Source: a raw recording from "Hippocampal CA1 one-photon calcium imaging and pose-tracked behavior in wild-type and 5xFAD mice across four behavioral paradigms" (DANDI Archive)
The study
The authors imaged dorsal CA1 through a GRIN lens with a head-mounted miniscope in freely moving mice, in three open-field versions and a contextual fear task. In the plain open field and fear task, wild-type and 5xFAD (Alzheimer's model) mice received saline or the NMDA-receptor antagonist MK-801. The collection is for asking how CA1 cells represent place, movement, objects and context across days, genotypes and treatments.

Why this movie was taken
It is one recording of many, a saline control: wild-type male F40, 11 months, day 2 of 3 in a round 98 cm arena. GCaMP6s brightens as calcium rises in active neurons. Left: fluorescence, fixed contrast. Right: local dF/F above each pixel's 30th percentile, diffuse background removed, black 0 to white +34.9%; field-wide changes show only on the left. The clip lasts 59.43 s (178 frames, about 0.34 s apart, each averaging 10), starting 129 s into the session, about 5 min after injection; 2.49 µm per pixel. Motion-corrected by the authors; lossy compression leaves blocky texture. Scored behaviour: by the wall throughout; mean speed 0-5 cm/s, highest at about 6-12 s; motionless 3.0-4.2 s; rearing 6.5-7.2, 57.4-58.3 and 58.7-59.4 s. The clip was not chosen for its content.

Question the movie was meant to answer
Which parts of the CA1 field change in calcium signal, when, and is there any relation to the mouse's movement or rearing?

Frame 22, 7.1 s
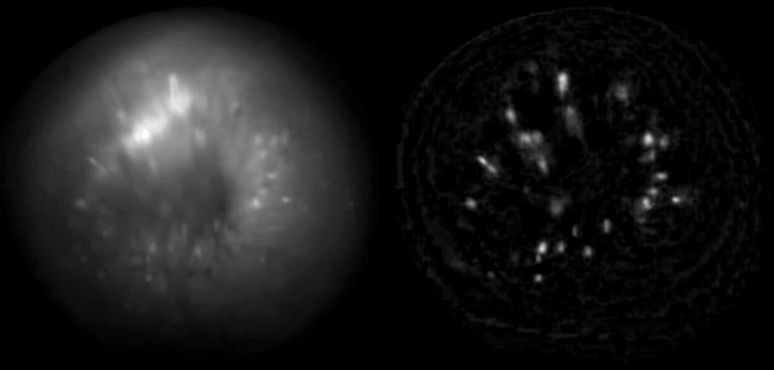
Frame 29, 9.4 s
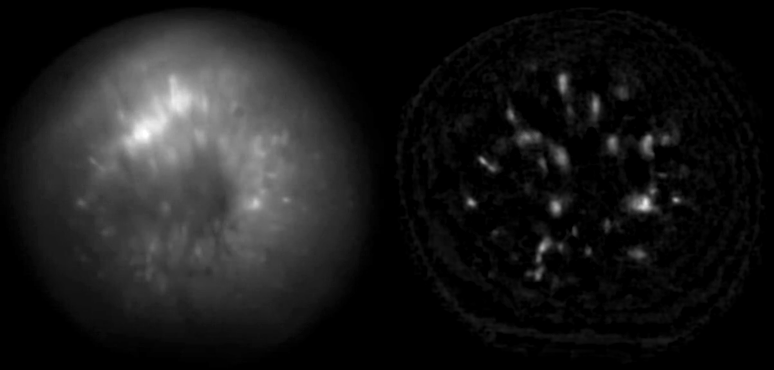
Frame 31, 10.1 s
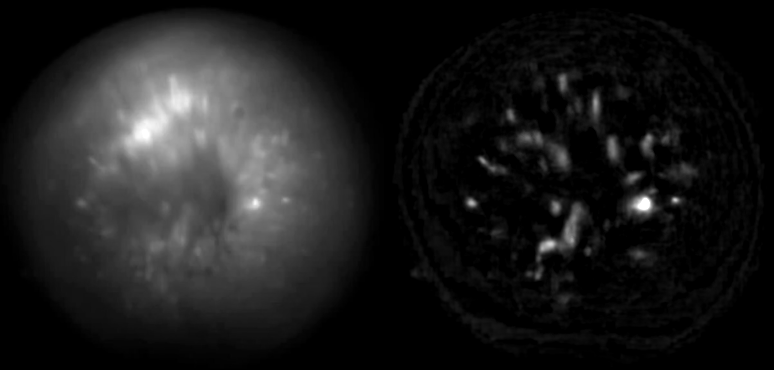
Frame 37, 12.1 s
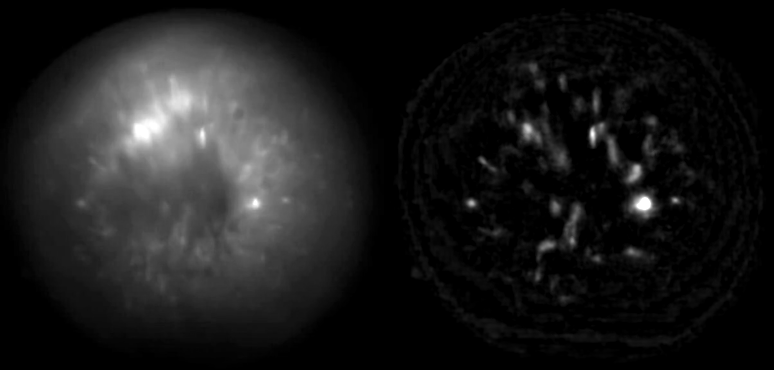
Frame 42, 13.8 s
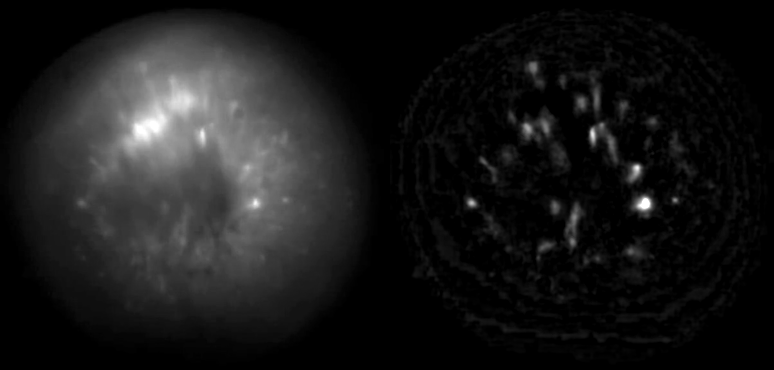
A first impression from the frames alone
The same four scattered CA1 sources switch on together at both rearing episodes. Seen: at 6.7-7.1 s and at 57.8-58.1 s calcium rises almost together in the same four places, within about 0.7 s of rears scored from 6.5 and 57.4 s. The group does not return strongly during the field-wide rises near 37 and 44 s, so a general brightening alone does not bring it back. Established: CA1 cells can carry place and behaviour-related signals. Inference: this could be a small assembly tied to rearing or to a wall location used for rearing. The right-hand cell becomes far stronger the second time, so the members do not scale together. There are only two episodes, both with field-wide rises, and position is not shown.

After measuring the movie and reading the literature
Same CA1 cell group lights up twice
In a one-minute recording, the same four scattered spots (six by automatic detection) in one mouse's hippocampus brightened together twice, 51 seconds apart, each time just after it was scored as rearing up, but two rears cannot show that rearing was the cause, and the group did not reassemble when the mouse reared a day earlier.

What cannot be shown comes first. A link to rearing needs many rears, the mouse's position and matched non-rear visits. This clip has two rear episodes and no position. The one check in the same mouse, a day earlier, came out against it.

The observation itself holds. Four of four named spots brighten in two of two episodes, at 6.6-7.05 s and 57.8-58.5 s, by 9-19 grey levels in the first against noise near 0.4, in the raw left panel. Weaker signals appear at some of the sites at 36-38, 41.6, 44 and 52 s, but never at all four together. Blind detection adds two members: six of the eight sources that rise at 6.4 s rise again at 57.4 s.

Is that more than two bursts overlapping? In the rear window shuffles seldom match it (p 0.0025-0.0175). But at the two loosest thresholds another pair of moments shares more sources (8 against 7 and 6), and the best of all pairs reaches the observed count in 9-22% of shuffles at three thresholds and about 1% at the other two. The map match is in the top 0.5% for pairs over 30 s apart; a few frame pairs correlate higher, carried by about two sources. The group was also chosen after looking.

Optics were checked. A 0.15 px shift does recur at both episodes, yet simulating it changes the sites by at most 0.18 grey levels, and blur or sharpening by at most 1.06. Fine contrast falls near rears, but also at 38 s without the group. A cell entering from another depth is not excluded. Frame averaging blurs onset order; it could not choose the same spots twice.

On day 1 all four sources are found, mostly firing separately. One of four, the right one, rises near the second bout. Three rise within 1.3 s before the first rear, expected by chance in 15% of shifts. In four other mice 2 of 44 rear pairs share more sources than shuffles at p < 0.05, about chance, while whole-map repeats are slightly raised, 6 of 50.

Brightness across the field begins rising before both scored rears, so arousal, starting to move, place or spontaneous synchrony remain open. The nearest paper I opened (PMC10611787) already shows event-linked CA1 assemblies in mice, including before the event first occurs. What would be new is a rear-timed example, and that is untested: I give it 0.08. Aligning these six sources to every rear in the deposited full session would decide it.

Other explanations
These are shares of one total, with the rear reading at 0.12.
1. Chance overlap of two bursts: 0.40. For: about 58 s has the most onsets in the clip (15 sources); at loose thresholds another pair of times shares more sources (8 versus 7 and 6); the four were picked after looking. Against: rear-window p 0.0025-0.0175; at the two strictest thresholds no other pair matches it.
2. Arousal, movement onset or another state change: 0.20. For: field rises first; episode 1 coincides with speed going from 0 to 4-5 cm/s. Against: about 2 cm/s at episode 2; faster running on day 1 does not assemble the group.
3. Place or head direction: 0.15. For: at the wall throughout; established CA1 coding. Against, weakly: binned speed suggests tens of cm of travel between episodes, so a return is unproven. Not testable here.
4. Spontaneous ensemble or awake sharp-wave-ripple synchrony: 0.08. For: synchronous CA1 calcium events partly coincide with ripples (PMC6435325). No electrical recording here, so untested.
5. Axial focus change with head tilt: 0.05. For: fine dark-structure contrast falls about 7-10% around rears and a small y shift recurs. Against: contrast tracks field brightness (r = -0.74) and falls at 38 s without the group; simulated blur or sharpening changes the sites by at most 1.06 grey levels against rises of 9-40; episode-1 signals outlast the rear. A cell entering from another plane is not simulated. The blood-vessel ratio was too coarse to count as evidence either way.

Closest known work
NEAREST, OPENED: PMC10611787 (passages). Mouse CA1 electrical recording: 136 of 851 putative pyramidal cells activated by air puffs, in location-independent assemblies that also exist before the first puff. Same: a CA1 subgroup co-activating with an event, and recurring ensembles. Differs: spikes, imposed stimulus, many trials, location varied. Left as new here: only a possible rear-timed example, untested.
PMC10105745 (passages opened): rats; hippocampal silencing during rears impairs memory, and rear-linked theta is cited. No imaged group.
PMC6435325 (passages opened): synchronous CA1 calcium events, some with ripples; no rearing passage found.
PMC11653891 (passages opened): miniscope co-active neuron pairs and ensembles before and after stress; no rear timing in the passages read.
PMC9744181 and PMC8775446 (keyword-opened only): no 'rearing' match; otherwise abstracts only. Miniscope CA1 activity in exploration.

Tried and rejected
Rejected: in-plane shift as cause (simulated change at most 0.18 grey levels); display or background subtraction as cause (left panel shows it); fixed order in the group; day-1 reassembly at a rear (the same measure finds strong single onsets there); a general rear effect on shared onsets (2 of 44 pairs).
Not general: field rise at rears. It is +18.7% and +14.7% in this clip but -6.8 to +6.6% in the other five movies.
Mixed: map repeats between rears in other mice. 6 of 50 pairs fall below 0.05 (2.5 expected; pairs are not independent): F41 2 of 19, F28 2 of 15, F37 2 of 6, F14 0 of 10. F14 also has one source-level pair, 38.0/45.9 s, sharing six (p = 0.02). F37 is scored rearing almost throughout, so its bout starts mean little.
Withdrawn from my first version: that vessel contrast shows no focus step (measure too coarse), and that each source decays at its own rate (three of four are 2.4-3.0 s; only the centre differs).
PROCESSING: averaging ten frames could make nearby onsets look simultaneous, but could not place the same sources in both episodes. One-photon imaging superimposes depths, so a spot may hold several cells. The 59 s excerpt limits the count to two and cuts off the second episode.

